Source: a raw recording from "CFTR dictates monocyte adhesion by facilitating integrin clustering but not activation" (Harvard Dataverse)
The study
The authors ask how CFTR, the channel mutated in cystic fibrosis, affects monocyte adhesion and the integrins involved. The flow-chamber recordings were made on three experiment days, with or without the chemokine CCL2 and with 0, 10 or 50 µM CFTR inhibitor, to compare monocyte behaviour under flow between conditions.

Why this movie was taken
It is one field of the CCL2, no-inhibitor condition, recorded 2022-09-14. 'Rolling' is the assay name, not a description of each cell. Monocyte source is not recorded here (other folders use human blood monocytes). The sheets label the run '5P10I10CCL2'; the paper describes a P-selectin and ICAM-1 coating. Greyscale is transmitted light with DIC-like relief; nothing is fluorescent and integrins cannot be seen. Dark bands at top and bottom appear to be channel walls. Flow is right to left (inferred from motion). Single panel, 512 x 512 px, about 0.97 µm per pixel (inferred). 200 frames, 0.3 s apart, 0 to 59.7 s: every third raw frame, fixed contrast, no registration. No addition during filming is recorded. Shear stress and time since perfusion began are unknown; cell density varies between fields.

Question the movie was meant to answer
How do monocytes exposed to CCL2, without CFTR inhibitor, move and interact with the coated surface under flow over one minute?

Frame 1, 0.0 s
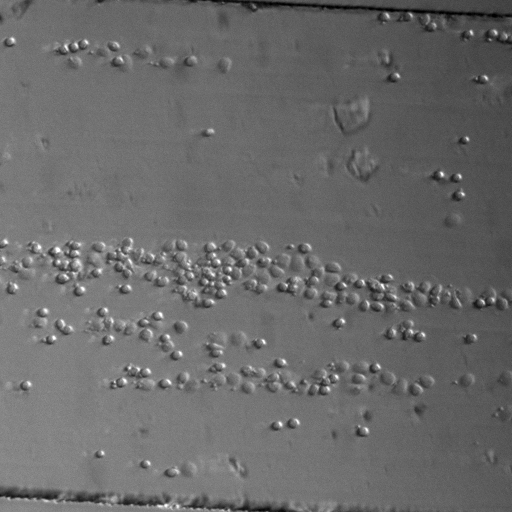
The system is a minimal inflamed vessel wall: monocytes carried by flow over a floor that the paper describes as coated with P-selectin and ICAM-1. From other work, monocyte PSGL-1 forms brief bonds with P-selectin that slow a cell into rolling. CCL2, acting through CCR2, then drives inside-out activation of integrins such as LFA-1 and Mac-1, which bind ICAM-1 and hold the cell against shear; adherent cells may then flatten and crawl. The wider study asks whether CFTR tunes this switch. This field, with CCL2 and CFTR uninhibited, provides a reference for that comparison.

The surface already carries many cells, so accumulation began before filming. Some are round and refractile, about 10 µm across, as expected of monocytes with little spreading. Others are broader and lower in contrast, probably flattened onto the coating, although some blurred ones could simply lie out of focus. The cells gather in bands running roughly along the flow, leaving wide areas nearly empty. Attached cells may capture followers downstream, but uneven coating or uneven cell delivery could produce the same pattern. Small granular bodies beside some cells may be platelets, blebs or fragments. One frame cannot separate rolling from firm arrest; displacement over the coming seconds will.

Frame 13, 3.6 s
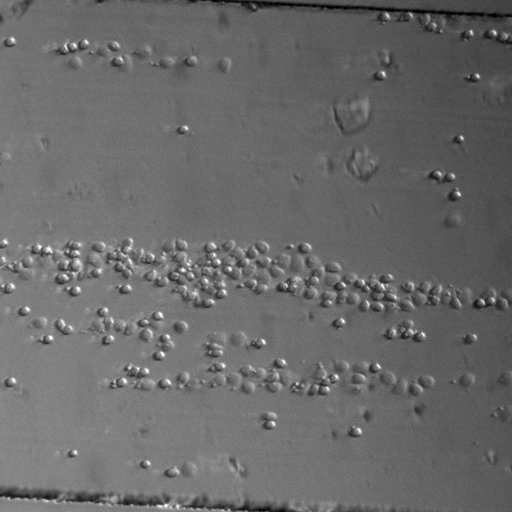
Monocytes in this field now separate into two states. Most cells in the bands hold position within about a pixel for 3.6 s, consistent with firm arrest. Several isolated round cells instead travel about 5 to 28 µm downstream, or roughly 1.5 to 8 µm/s. They move unevenly: the small cell near the lower wall creeps, then surges between 2.4 and 3.0 s. Such slow, jerky motion fits rolling, with P-selectin–PSGL-1 bonds forming ahead and breaking behind; a surge is probably a lost tether before the next one loads. Roundness therefore does not predict state, since other round cells stay put.

Neighbours also matter. Near the lower wall, a rolling cell catches a slower one downstream and ends up flanking it. Within the main band, several bright cells leave a clump and slide about 30 µm between roughly 1.2 and 3.6 s, exposing low-contrast, flattened cells that do not move. The bright cells were probably lying on or against these and sharing few bonds with the coating. CCL2 exposure has evidently not arrested every cell, but whether rollers lack integrin activation, or simply arrived recently, cannot be seen.

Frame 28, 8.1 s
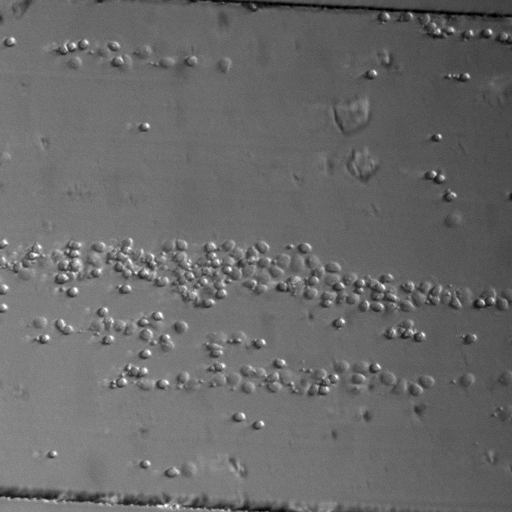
Most monocytes in the bands keep their places, so their bonds have now resisted flow for 8 s, strengthening the case for firm arrest. The rollers stay reversible. The flanking pair near the lower wall separates: one cell advances about 29 µm (6.5 µm/s), the other only 10 µm, so their encounter did not hold either one. An isolated cell in the upper open lane covers about 36 µm, starting fast, nearly stalling around 7 s, then moving again. Differing selectin-bond number or patchy ligand could explain this spread.

Just upstream of that pair, another round cell rolls about 8 µm, then vanishes between 5.7 and 6.0 s, most likely swept off when its last bonds failed. Slow motion is therefore not a guaranteed prelude to arrest.

Held cells can also capture others from the flow. Along the upper wall, two newcomers appear on a held cell at 4.8 s, slip about 20–30 µm downstream after 5.4 s, and come to rest against a small held cluster by 6.3 s. Tethers to those cells or to the coating could have stopped them. In the main band, a bright cell or small clump advances among stationary cells, fastest from 5.1 to 6.0 s, then slows against downstream neighbours.

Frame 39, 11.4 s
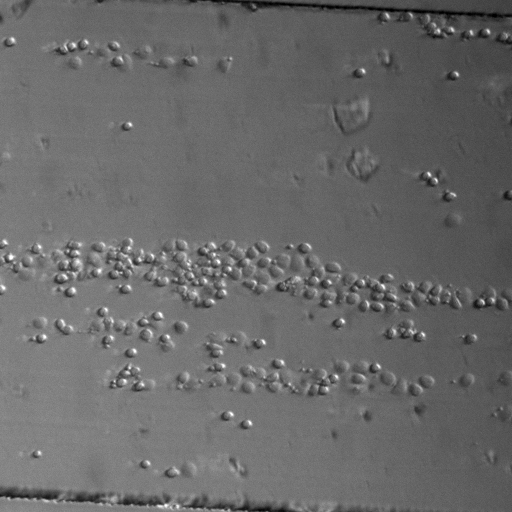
The rolling monocytes travel more evenly in this interval, which suggests that selectin bonds are forming and breaking in near balance. The upper-lane cell covers about 17 µm (5 µm/s) without its earlier stall. Two cells below the bands each move about 11 µm and keep their spacing, consistent with similar local shear and ligand density rather than with any contact between them.

That balance can still fail. The small round cell above the close pair upstream barely moves until 8.7 s, is replaced by a short streak along the flow at 9.3 s, then is gone. It probably lost its last bonds and was swept away, so a brief standstill here is not proof of firm arrest.

At the downstream end of the lower band, a round cell rolls about 23 µm past or over a flattened cell and slows against a small cluster, while cells there shift and pack more tightly. Held cells probably block followers, or offer tethers through PSGL-1 and L-selectin, but neither can be seen. Most of the main band stays put.

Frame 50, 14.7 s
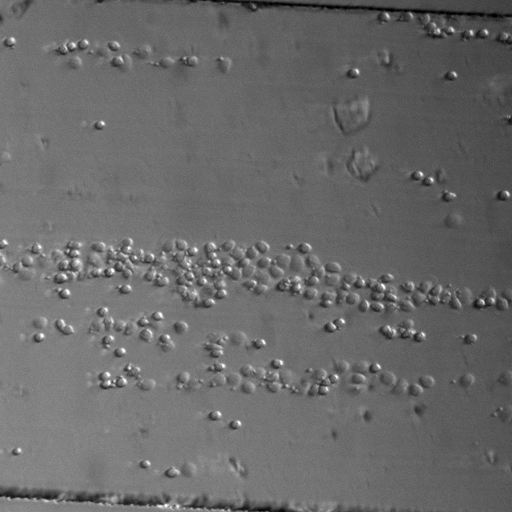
Contact with other cells delays these monocytes but does not commit them to arrest. At the downstream end of the lower band, one cell jumps about 13 µm along the cluster by 12.0 s, then slows to a few µm/s. A second cell, rolling in past the flattened cell, overlaps a cluster member by 13.2 s. The two come apart by 14.7 s, one of them having advanced to the cluster's front edge. The follower either climbed over its neighbour or displaced it; their overlap hides which. The blocking I proposed earlier is therefore temporary, and those cells were not all firmly held. Below the main band, a lone round cell becomes a touching pair by about 14.1 s; the newcomer's arrival path is unclear.

Some rollers now appear to stop. The leading cell of the close pair upstream in the upper lane has rolled about 20 µm since the start and is nearly still by about 14.1 s. A round cell just below the main band's downstream end surges about 5 µm at 11.4 s, then barely shifts. Chemokine-driven integrin binding to ICAM-1 would do this, but a few seconds cannot yet tell arrest from a pause.

Others continue: the upper-lane cell covers 26 µm (8 µm/s, faster than before), while the two below the bands move only 10–12 µm. Most band cells still hold.

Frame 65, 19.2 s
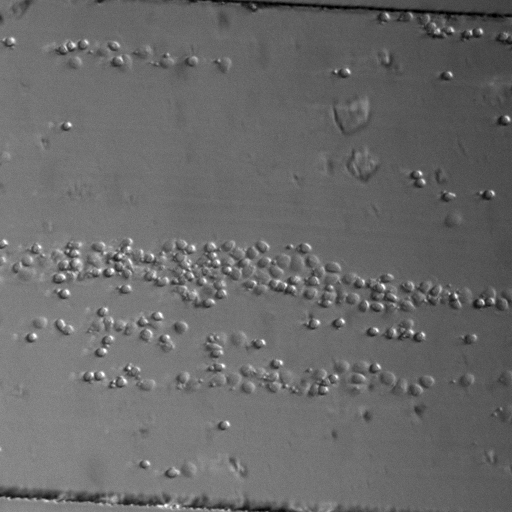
The rolling monocytes now show that neighbours on similar surface can meet opposite fates, which points to chance bond failure or micron-scale differences in ligand. Of the two cells rolling below the bands, the leader lurches about 36 µm between 14.7 and 15.6 s, nearly stops by 16.2 s, then is gone by 16.5 s. It probably lost its tethers, was briefly recaptured, then was swept away. Its partner creeps only 11 µm and stays attached, so their earlier matched speed did not mean equally secure bonding.

The two rollers that had just stopped stay put: the leader of the close upstream pair and the cell below the main band's downstream end each shift by about 1 µm or less in 4.5 s. That favours arrest over a pause between selectin bonds.

Cell contacts also prove reversible. The touching pair below the main band splits by 16.2 s: one member advances about 18 µm while the other holds. At the downstream end of the lower band, two cells roll about 16 µm clear of their cluster, as does one from a cluster upstream. The compact clump in the main band spreads into a chain along the flow, as though shear draws loosely held cells past firmer ones. Most band cells still resist flow.

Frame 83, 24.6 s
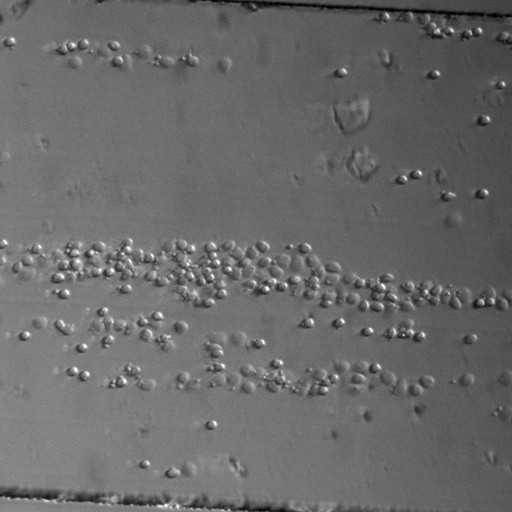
The rolling monocytes show here that a slow neighbour can hold a follower back without capturing it. At the downstream end of the lower band, the rear cell of a touching pair creeps at about 1 µm/s behind its leader until 21.9 s. It then slips round the leader's side at roughly 10 µm/s and ends up ahead, slowing again by 24.6 s, while the leader moves only about 4 µm overall. Simple obstruction or weak cell–cell tethers could have caused the delay. The leader's own attachment must have been the firmer of the two.

In the upstream part of the upper lane, the close pair separates. The leader, a roller until about 14 s, has now kept its place within about 1.5 µm for 10 s, while its follower rolls past it and about 18 µm onward. Contact therefore did not hold the follower, and the leader's arrest is probably its own adhesion to the coating. Engaged integrins are the likely cause, but remain unseen.

The long-tracked upper-lane roller accelerates, averaging about 13 µm/s with a surge after 21.0 s, and leaves downstream without arresting. Its bond number probably fell. The lone roller below the bands keeps to about 2 µm/s, and a newcomer enters upstream. Most band cells still hold, though several along the main band's lower edge shift downstream.

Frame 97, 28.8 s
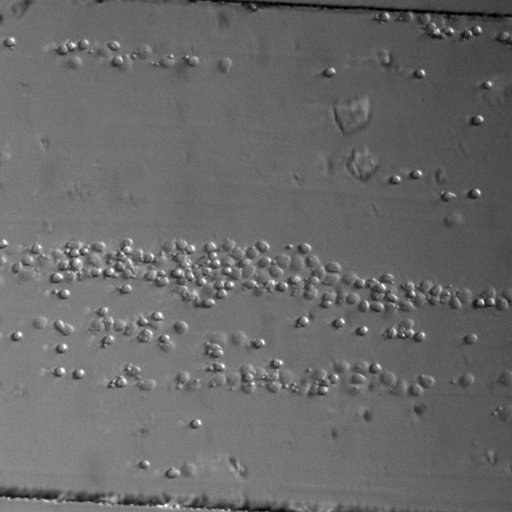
The rolling monocytes pass through a quieter phase: about a dozen isolated cells creep roughly 5–20 µm (about 1–5 µm/s), with no sustained surge and no clear loss from the surface. Selectin bond formation therefore probably matches breakage in most of them. In neutrophils, β2 integrins switched on by P-selectin contact slow rolling by binding ICAM-1 (PMC9692129), so slow motion here could already involve integrins, without CCL2 being the only trigger. A few cells have gone further: the two that rolled until about 12 and 14 s have not moved by more than about 1 µm since 19.2 s, which fits firm arrest.

The close pair at the downstream end of the lower band keeps separating. The cell that slipped ahead covers about 13 µm and its neighbour about 6 µm, which supports the idea that the slower one is better anchored.

Crowded cells do the abrupt moving. In the lower band, bright cells from a clump advance about 20–25 µm between roughly 26 and 28.8 s, spreading past or over flattened cells that hold. Along the main band's lower edge, another clump strings out along the flow. These cells were probably held largely by neighbours, while the flattened ones resist shear on their own adhesions.

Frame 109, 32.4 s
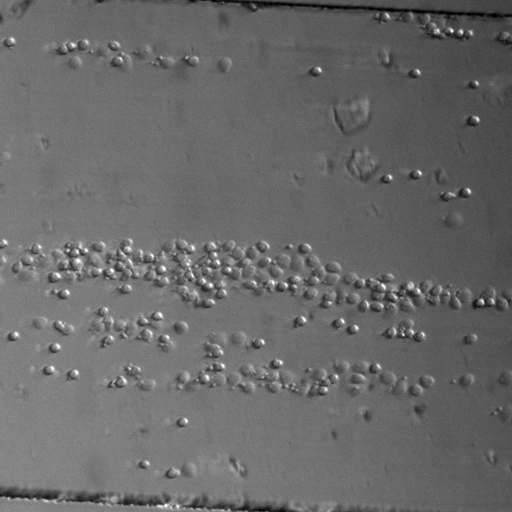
The rolling monocytes mostly keep creeping, while the larger jumps again come from a crowd. In the lower band, a bright cell leaves a stacked clump and travels roughly 40 µm downstream, much of it after 31.2 s. It crosses over or beside a flattened cell at 31.8 s and is clear of it by 32.4 s. The flattened cell stays put, which fits a firm substrate attachment of its own; the traveller probably had few bonds to the coating and was freed once its neighbours stopped holding it. It slows beyond, but is not captured by that contact.

Isolated rollers again cover about 3–13 µm (1–4 µm/s) without bursts, and several round cells beside them hold still. The separating pair at the lower band's downstream end widens its gap further, by 10 versus 6 µm. Near the upper wall, a loose cell drops into line with a small chain, probably obstructed or tethered there. Most main-band cells hold, although a few at its lower edge shift about 10 µm.

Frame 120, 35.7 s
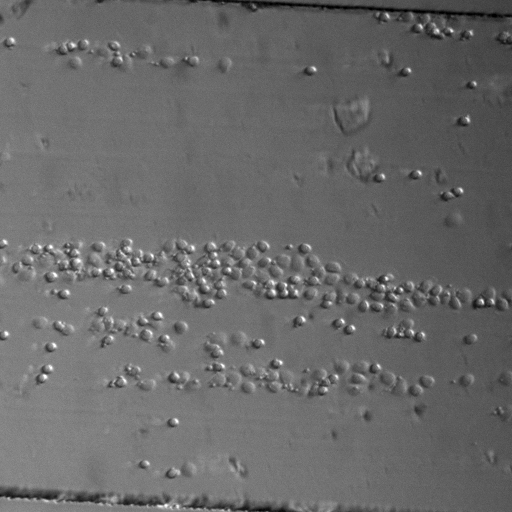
The monocytes show again that bond loss and recapture can alternate within a second. Downstream of the lower band, a round cell creeps until 33.6 s, then jumps about 24 µm in 0.6 s (roughly 40 µm/s). It pulls up beside a slow neighbour by 34.2 s and creeps on at 1–2 µm/s, touching it. New selectin bonds, contact with the neighbour, or both could have braked it; the neighbour barely moves.

In the lower band, a bright cell, probably the earlier traveller, crosses another flattened cell and emerges downstream, about 29 µm along. The flattened cell again holds, supporting firm substrate adhesion. A loose cell also leaves a small cluster in the main band, advancing about 19 µm, and bright cells gather along that band's lower edge, their origin unclear.

Isolated rollers cover mostly 3–9 µm (1–3 µm/s). In the upper open lane, one catches a nearly stationary cell and now touches it. Given earlier separations, this contact need not become arrest.

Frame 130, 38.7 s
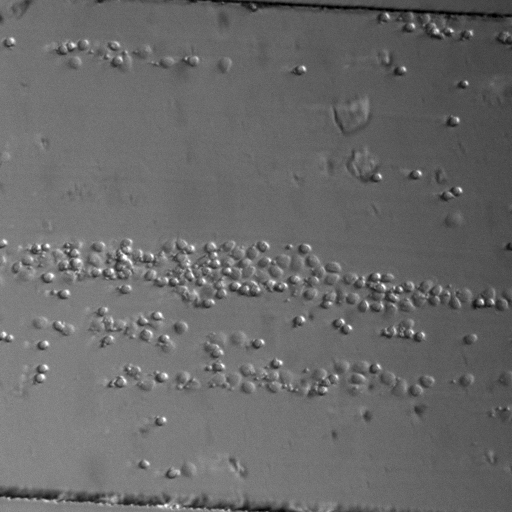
The monocytes in the main band show a group failing together: along its lower edge, a clump of about five bright round cells breaks loose and moves some 35 µm downstream. The cells bunch and overlap from 36.3 to about 37.8 s, then lie in a short row by 38.1 s and barely advance afterwards. Stacked cells catch more drag and share fewer bonds with the coating, so the pile probably slid or tumbled as a unit. It may have been recaptured once its members regained contact with the coating or with held cells. Flattened neighbours beside their path stay put.

In the lower band, the bright cell that crossed a flattened one now clears it by about 12 µm, and the flattened cell again holds.

Isolated rollers mostly cover 3–12 µm (1–4 µm/s) without surges, while others stay still. The touching pair in the upper lane remains together and nearly stationary, too briefly to call arrest. Near the upper wall, one cell leaves its chain, so that hold was temporary.

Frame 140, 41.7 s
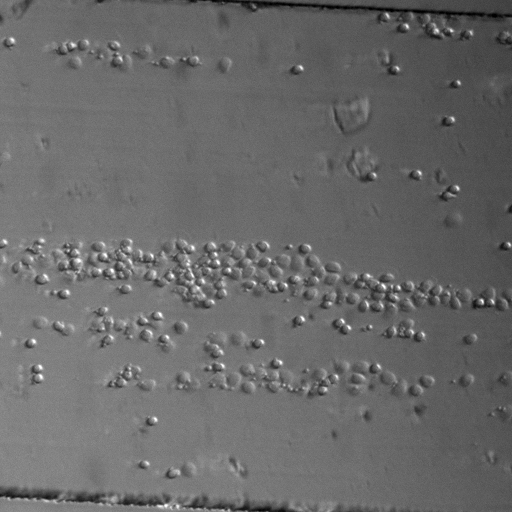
The monocytes show that the main band's lower-edge group was only temporarily recaptured. Its row barely advances until about 40.2 s, then slides roughly 30–40 µm by 40.8 s and piles onto a flattened patch downstream, where it slows again. This stop-and-go motion as a group fits cells sharing few bonds with the coating: one failure probably loads the rest until all slip, and the firmer cells ahead then brake them. The flattened cells stay put, again suggesting adhesion of their own.

A round cell in the lower band does the same alone. After holding or creeping until 41.1 s, it jumps about 22 µm in 0.6 s, past or over a flattened cell, and stops against a small cluster. Collision or new tethers could have braked it.

Isolated rollers cover about 3–12 µm (1–4 µm/s), and the side-by-side pair downstream of the bands creeps about 5 µm together. In the upper-lane pair, one cell edges forward about 4 µm alongside its stationary partner, so contact alone has not immobilised it. Most band cells still hold.

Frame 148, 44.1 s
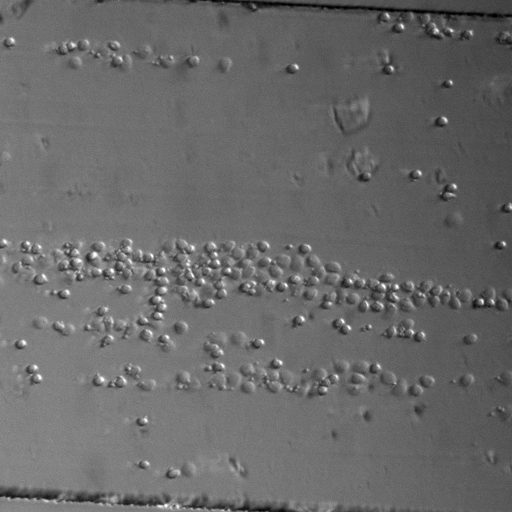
The monocytes in the main band's lower-edge pile let go again, and this time are checked side by side. From 42.0 s the round cells work past the flattened patch and bunch at its downstream side. Between 43.2 and 43.8 s three of them slide about 5–20 µm further and line up with two cells already at the band's edge. Together they form a chain of five across the flow that bridges the band to a cell already held in the cluster below. The chain hardly shifts by 44.1 s. Its middle cells have open coating ahead, so obstruction alone cannot hold them; new selectin bonds or tethers to neighbours anchored at the ends probably do, though 0.3 s is too short to call arrest. The flattened patch they leave exposed stays put.

In the lower band, a bright cell squeezes over or past its small cluster and advances about 30 µm after 42.9 s, so that stop was also temporary.

Isolated rollers creep 4–10 µm (2–4 µm/s). In the side-by-side downstream pair, one cell advances 5 µm while its partner nearly holds.

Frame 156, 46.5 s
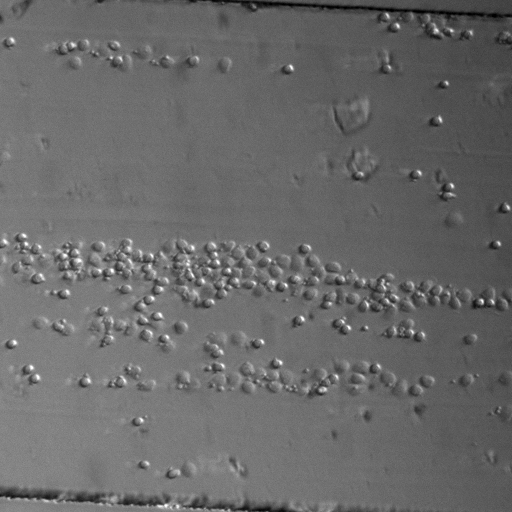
The monocyte chain bridging the main band to the cluster below gives way in its middle, where no held cell lies ahead. It keeps its line until about 45.6 s while creeping slightly, then bows downstream. One middle cell speeds up from about 3 to nearly 20 µm/s, moving some 21 µm in all, and the neighbour above it follows by about 7 µm. The end cell against the cluster stays put, and a gap opens beside it. This favours weak cell–cell tethers borrowing anchorage from the ends, although failing selectin bonds could look similar.

At the downstream end of the main band, a cell appears to be captured from fast flow: a streak along the band's edge at 46.2 s is followed by a sharp, round newcomer beside held cells at 46.5 s. Whether it stays is unknown.

A lower-band cell rolls steadily away from its held neighbours, about 13 µm at 5–6 µm/s. Isolated rollers creep mostly 4–9 µm, and most band cells hold.

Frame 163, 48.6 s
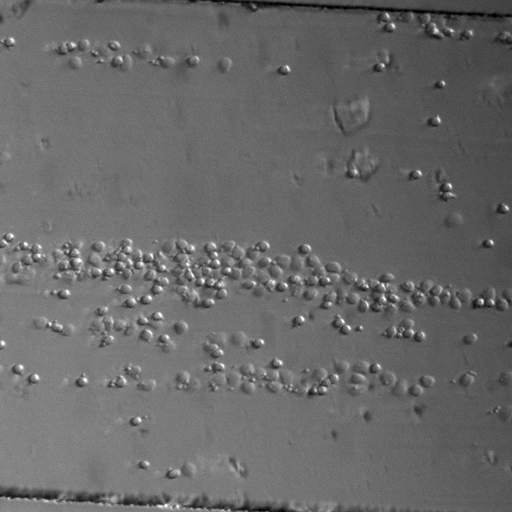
The monocyte that led the bowed chain brakes on open coating, so bonds of its own to the floor now look more likely. It jumps about 7 µm by 46.8 s (over 20 µm/s), then creeps only about 3 µm by 48.6 s, with no cell ahead and a visible gap to its neighbour. This weakens my emphasis on cell–cell tethers, though a thin membrane tether would be invisible.

At the downstream end of the main band, the newcomer captured from the flow does not arrest: it rolls on about 13 µm along the upper edge, past the held cells it landed beside. Its capture was probably by selectin bonds alone. A round cell on the lower edge there creeps slowly through 48.3 s, then is replaced at 48.6 s by a faint smear downstream; its bonds probably failed abruptly. Another cell advances about 12 µm between 46.8 and 48.0 s and stops behind held cells.

In the side-by-side downstream pair, one cell moves about 9 µm and its partner about 1 µm, so contact again fails to hold both. Isolated rollers mostly creep 2–7 µm, and most band cells hold.

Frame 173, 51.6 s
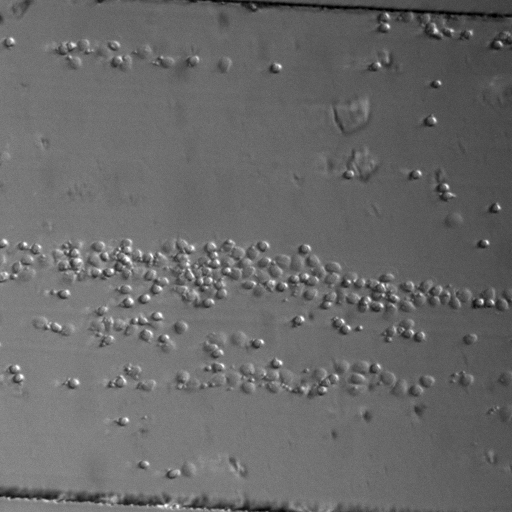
The monocytes show that a lost cell can be regained almost at once. At the downstream end of the main band, a round cell sits by 48.9 s at the downstream end of the smear seen at 48.6 s, about 26 µm from where the lower-edge cell had been, and afterwards creeps only about 4 µm. That cell was therefore probably caught slipping and retethered within about 0.6 s, although a different arriving cell could explain it. A flattened cell lies exposed where it slid away. The earlier newcomer on the upper edge keeps rolling and leaves downstream by about 50 s.

Downstream of the lower band, one of two isolated cells creeps about 3–4 µm until 51.0 s, then jumps about 11 µm in 0.6 s and draws up against its slower neighbour; contact or fresh selectin bonds may have braked it. Inside the main band, bright cells advance roughly 20–25 µm among held cells and gather at a downstream clump, again suggesting weak anchorage.

The former chain leader creeps only about 3 µm more on open coating, supporting bonds of its own. Isolated rollers cover mostly 3–13 µm (1–4 µm/s), and most band cells hold.

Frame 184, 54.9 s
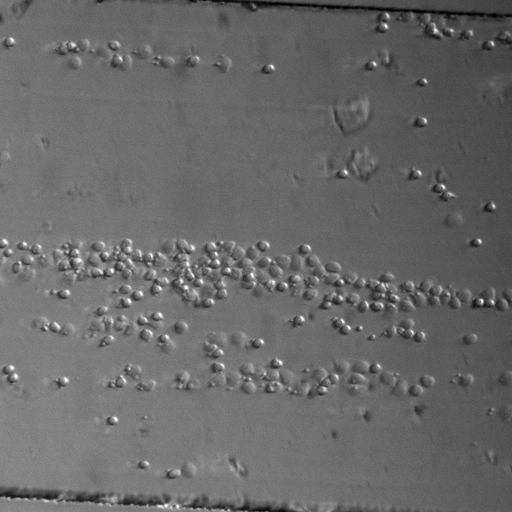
The monocytes again show stacked cells moving while flattened ones hold. In the main band, several bright cells from the downstream clump advance roughly 10–20 µm by about 53.4 s, exposing a flattened cell that keeps its place. They then slow against others. A cell in the cluster below moves about 14 µm, most of it by 53.4 s, and settles over or beside another flattened cell. Upper cells probably share few bonds with the coating, and held cells brake them.

The side-by-side pair downstream of the lower band advances about 6 µm together. Cell–cell tethers could couple them, but matched rolling on their own selectin bonds would look the same.

The former chain leader creeps only about 3 µm, while its upstream neighbour gains about 7 µm and narrows their gap, which further weakens the idea that the chain restrains it. Isolated rollers mostly cover 3–14 µm (1–4 µm/s), two round cells near the lower wall stay still, and most band cells hold. Motion and adhesion therefore still coexist late in the minute.

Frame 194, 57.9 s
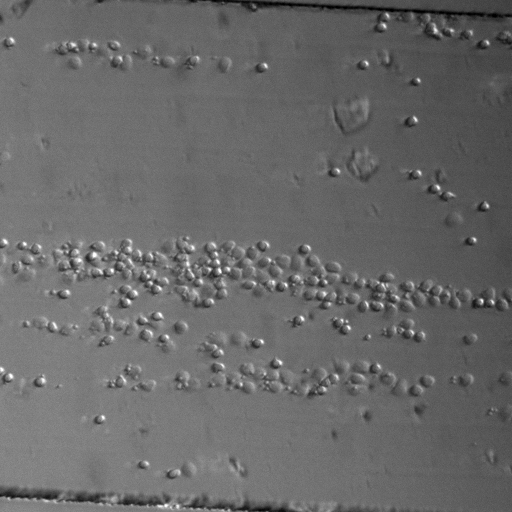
The monocytes continue to switch between holding and slipping as the minute ends. Downstream of the lower band, a lone round cell creeps only about 3 µm until 56.4 s, then accelerates and covers about 12 µm between 57.3 and 57.9 s (roughly 20 µm/s). A small granule lies in its wake by 57.9 s, possibly a fragment or platelet left behind as its last bonds failed, although a drifting particle could explain it.

In the main band, loosely held bright cells slide roughly 25–35 µm, mostly by 57.0 s. They uncover flattened cells that stay put, then stall among held neighbours, which fits weak anchorage of stacked cells.

Isolated rollers creep mostly 4–13 µm (1–4 µm/s). In a close pair in the open lane above the main band, one cell advances about 5 µm while the other holds. A small granule also travels about 12 µm to a held pair, so not all moving bodies are monocytes. Most band cells still resist flow, but integrin activation remains inferred.

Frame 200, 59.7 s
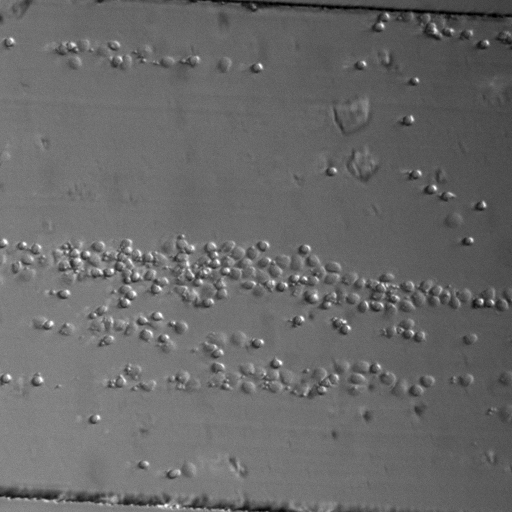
The monocytes end the minute still divided between firm holders and reversible rollers. The lone cell downstream of the lower band that had just surged now creeps only about 2 µm in 1.8 s, so it was probably recaptured by new selectin bonds on open coating. The granule in its wake stays put, which argues against a drifting particle and fits a fragment or platelet stuck to the floor, though the cell may simply have uncovered it.

In the main band, a few bright cells still slip roughly 10–15 µm among held neighbours. One leaves the lower end of a column after about 59.1 s, while the cells above it largely hold. The former chain leader and its follower are now almost still below the band, each moving about 1 µm or less, so their long deceleration may be ending in arrest. Other isolated rollers creep mostly 2–5 µm (1–3 µm/s). Two cells that rolled early, one in the upper lane and one below the main band's downstream end, have now held for about 45 s, and two captured at the upper wall around 6 s remain there.

CCL2 without CFTR inhibition thus accompanies widespread holding, and some arrest during the minute, but not universal arrest. Attributing either behaviour to CCL2, CFTR or integrin state needs the comparison conditions.

